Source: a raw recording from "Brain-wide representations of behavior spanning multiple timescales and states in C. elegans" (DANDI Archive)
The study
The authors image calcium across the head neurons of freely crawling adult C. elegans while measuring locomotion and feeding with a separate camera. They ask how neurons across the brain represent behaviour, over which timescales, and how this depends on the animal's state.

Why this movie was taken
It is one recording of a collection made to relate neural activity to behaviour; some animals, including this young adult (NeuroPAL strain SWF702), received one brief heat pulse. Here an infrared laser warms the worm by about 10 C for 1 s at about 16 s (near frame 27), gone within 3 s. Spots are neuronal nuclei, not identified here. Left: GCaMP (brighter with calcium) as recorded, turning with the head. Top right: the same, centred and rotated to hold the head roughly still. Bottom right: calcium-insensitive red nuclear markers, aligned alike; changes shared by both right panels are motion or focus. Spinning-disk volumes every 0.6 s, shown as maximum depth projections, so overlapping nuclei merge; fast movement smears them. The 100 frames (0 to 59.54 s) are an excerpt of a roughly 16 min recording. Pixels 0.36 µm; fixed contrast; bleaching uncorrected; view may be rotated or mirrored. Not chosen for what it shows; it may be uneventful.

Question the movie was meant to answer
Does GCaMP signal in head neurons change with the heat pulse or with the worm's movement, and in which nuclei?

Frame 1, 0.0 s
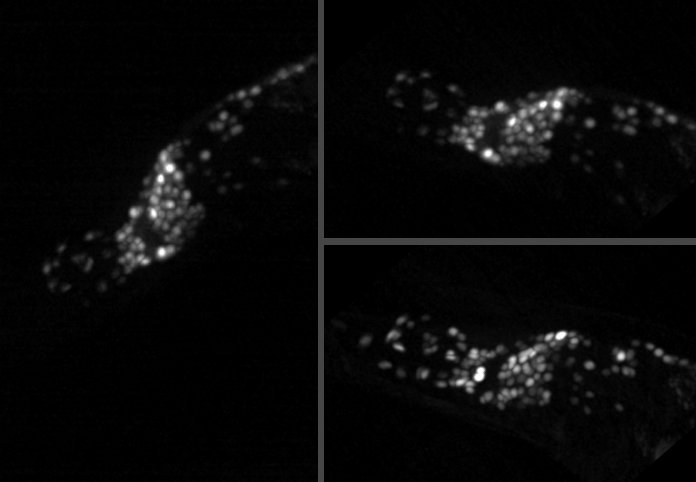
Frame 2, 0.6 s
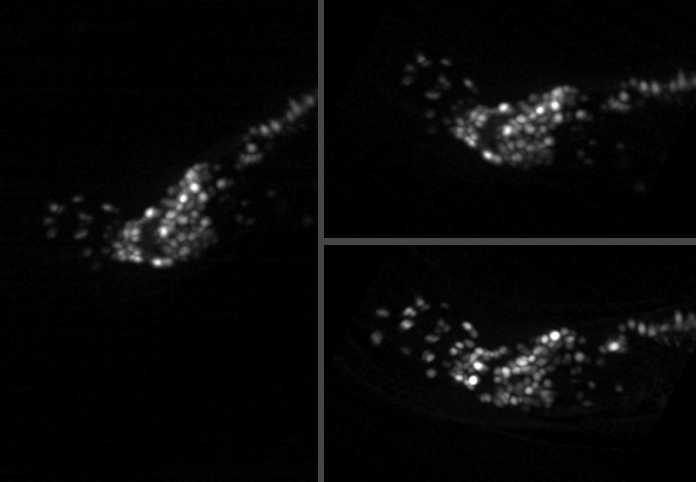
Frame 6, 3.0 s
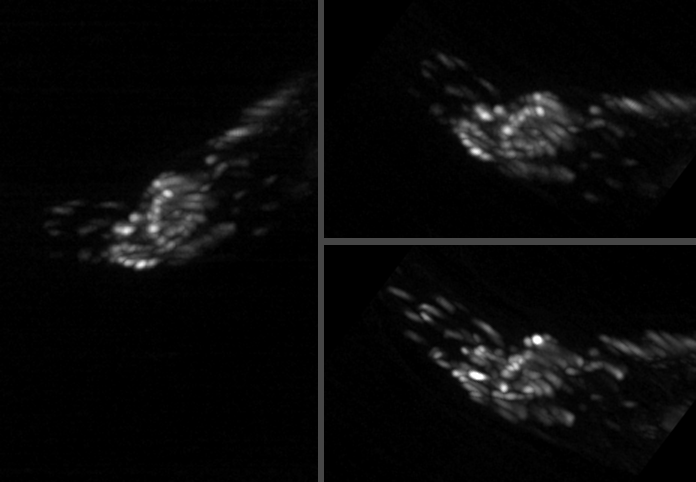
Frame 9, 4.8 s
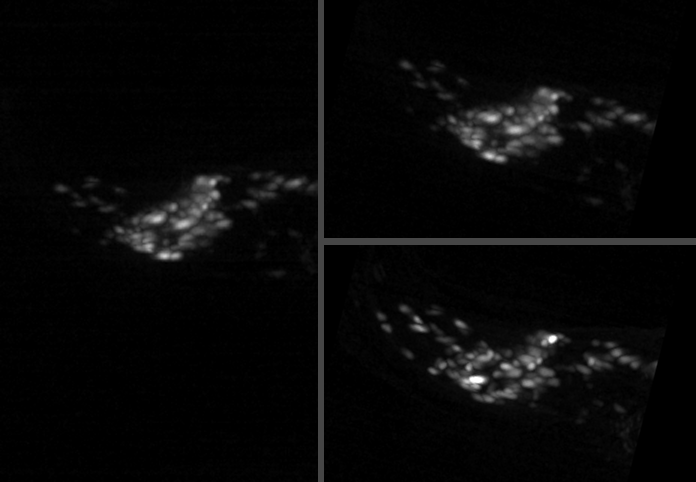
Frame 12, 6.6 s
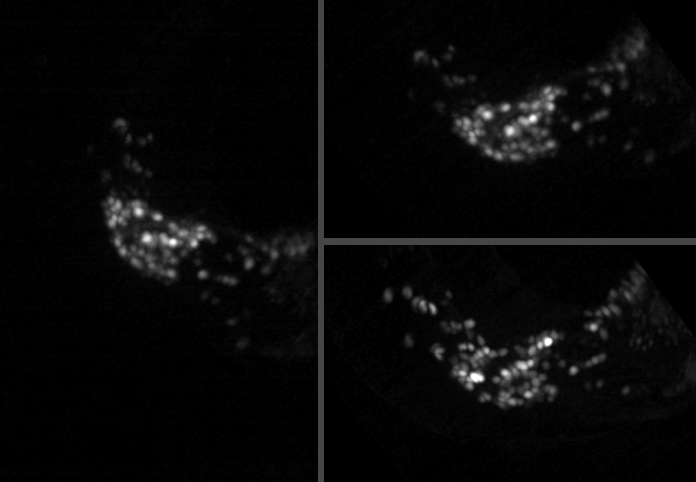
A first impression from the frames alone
Two opposed sets of neurons exchange calcium at the changes of crawling direction, with or without heat. Frames: the row behind the ring dominates GCaMP in all three tracked reversals (2.4-19.8, 33.1-40.3, 48.7 s to end). The dorsal-edge and posterior ventral nuclei dominate at the start, at 23-33 s and at 43-48 s. The exchange recurs long after the warmth has gone, with the red marker not changing in step. Established: reversal and forward command circuits are described as opposing, so alternation is expected in kind. Inference: direction state explains more of the visible nuclear GCaMP than the pulse does.

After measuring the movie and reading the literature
Forward and backward neurons trade places, as expected
When this worm switches between crawling forwards and backwards, one small group of head nerve cells brightens while another dims, a few seconds late and also long after the heat pulse, much as the worm's known forward and backward control cells do, although head posture changed along with direction here.

A crawling worm moves forwards or backwards, and opposed groups of neurons are known to mark these states. The first reader saw two groups of head nuclei exchange brightness as this animal changed direction. The exchange is there; its tie to direction alone is less certain, and it is not new.

I tracked nuclei on the calcium-insensitive red channel. At five direction changes, seven nuclei (four forward, three in the row behind the ring) changed GCaMP/red as expected by over 20% in 33 of 35 cases, against 8 of 35 for red alone. They were picked on this movie, so the fairer test is choosing nuclei on one half and testing on the other: r=0.92 and 0.88, beyond circular shifts, though red also managed 0.58 (p 0.01) in one half. The sets oppose each other at -0.78 to -0.88.

The main test against a direction reading is posture. Head posture changed with direction here (r up to 0.58). With posture and red removed, held-out prediction of direction drops to 0.44 and 0.25 (p 0.06, 0.22), while the two sets still oppose each other (-0.84, -0.74) and red is null. So the exchange is not simply motion, but this clip cannot fully separate direction from posture.

Repeats are mixed: 4 of 5 other movies pass in some held-out half, but only 5 of 10 halves, with red passing 3 of 10; the unheated 16049365 is the only one passing both. After posture removal 2 of 10 halves pass.

Details to correct: the exchange lags each of four switches by 2.1-3.3 s; the forward nuclei stay bright through a near pause; and the labels are probably upside down, since cord nuclei leave along the top, although the archive note disagrees unless the view is mirrored.

Heat explains little of the exchange. Direction adds a median 0.20 of variance explained over 31 nuclei, pulse or step terms 0.02-0.08; direction wins in 23 of 31. A few nuclei fit heat terms better, and with one pulse, inside a reversal already under way, heat-responsive cells are not excluded.

The relation is in print. A model paper using 22 datasets of this same study plots AVB, RIB and RID anticorrelated with AVA, AVE, RIM and AIB; others report direction-tuned neurons in moving worms and the slow forward rise of RID. The source paper could not be opened. Cell names here are untested. I put the known command states at 85%, posture coding at 8%, with artefact, heat and speed sharing the rest.

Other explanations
1. Head posture or bending coded by these cells, rather than direction: about 8%. For: posture tracks direction (r up to 0.58) and removing it takes most held-out prediction away. Against: posture that changes with direction is expected to absorb a true direction signal, and the published cells of this kind follow direction.
2. Motion, focus or projection artefact: about 4%. For: red predicts direction in one held-out half (0.58, p 0.01) and the red difference reaches 0.40 after 20 s. Against: red moves as expected in 8 of 35 cases, against 34 of 35 for GCaMP, and is null after posture removal.
3. Heat: about 2%. For: (135,203) is fitted by a step (0.55) better than by direction (0.28), (152,258) by a 5 s decay (0.33 against 0.01), and (123,214) by a 15 s decay (0.30 against 0.03). Against: the exchange recurs at three switches more than 15 s after the pulse and the held-out test passes in unheated animals.
4. Speed rather than direction: about 1%. Against: the forward set is maximal at near-zero velocity (a check with the caption).

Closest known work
Nearest: PMC12768384 (opened). Same study's data with named cells: forward AVB, RIB, RID anticorrelated with reversal AVA, AVE, RIM, AIB. Nothing in kind is left as new here; this adds one unnamed 60 s example.
PMC7014571 (opened): forward-active neurons correlated with each other and negatively with reverse-active ones; immobilised animals.
PMC8439659 (opened): moving worms, neurons tuned to forward or backward movement; AVA peaks near the end of reversals and decays slowly, like the lag here. It also finds curvature-tuned neurons, relevant to the posture rival.
PMC5120884 (opened): RID low in reversals, high forwards, peak about 10 s late; single cell.
PMC7338056 (opened): infrared heating of the head evokes reversals; RIB falls in reversals and rises at the transition.
PMC8570696 (opened): AIB, AVA, RIM reversal-active; AIY, RIB, AVB forward-active.
PMC13277833 (opened): aversive states; cites a stable response to one noxious heat stimulus.

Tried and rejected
Plain correlation with an unsmoothed reversal trace understates the effect because of the lag (raw 0.66 against 0.88 smoothed). The dip at frame 29 (16.8 s), just after the pulse, is a smear in both channels, not a heat response. Edge nuclei such as (144,246) follow direction in red as well and were left out. Frames at 2.4-9 s are partly badly registered. A check failed on a print error and was rerun as a check. PMC10861084, tried from memory as the source, was unrelated.

Could processing have produced it? Maximum projection merges nuclei and head roll can swap them, but spot size does not matter and red does not follow; this cannot be excluded without the volumes. No averaging over animals was used. The excerpt is 60 s of 16 min, with five switches, so circular-shift tests have little power.

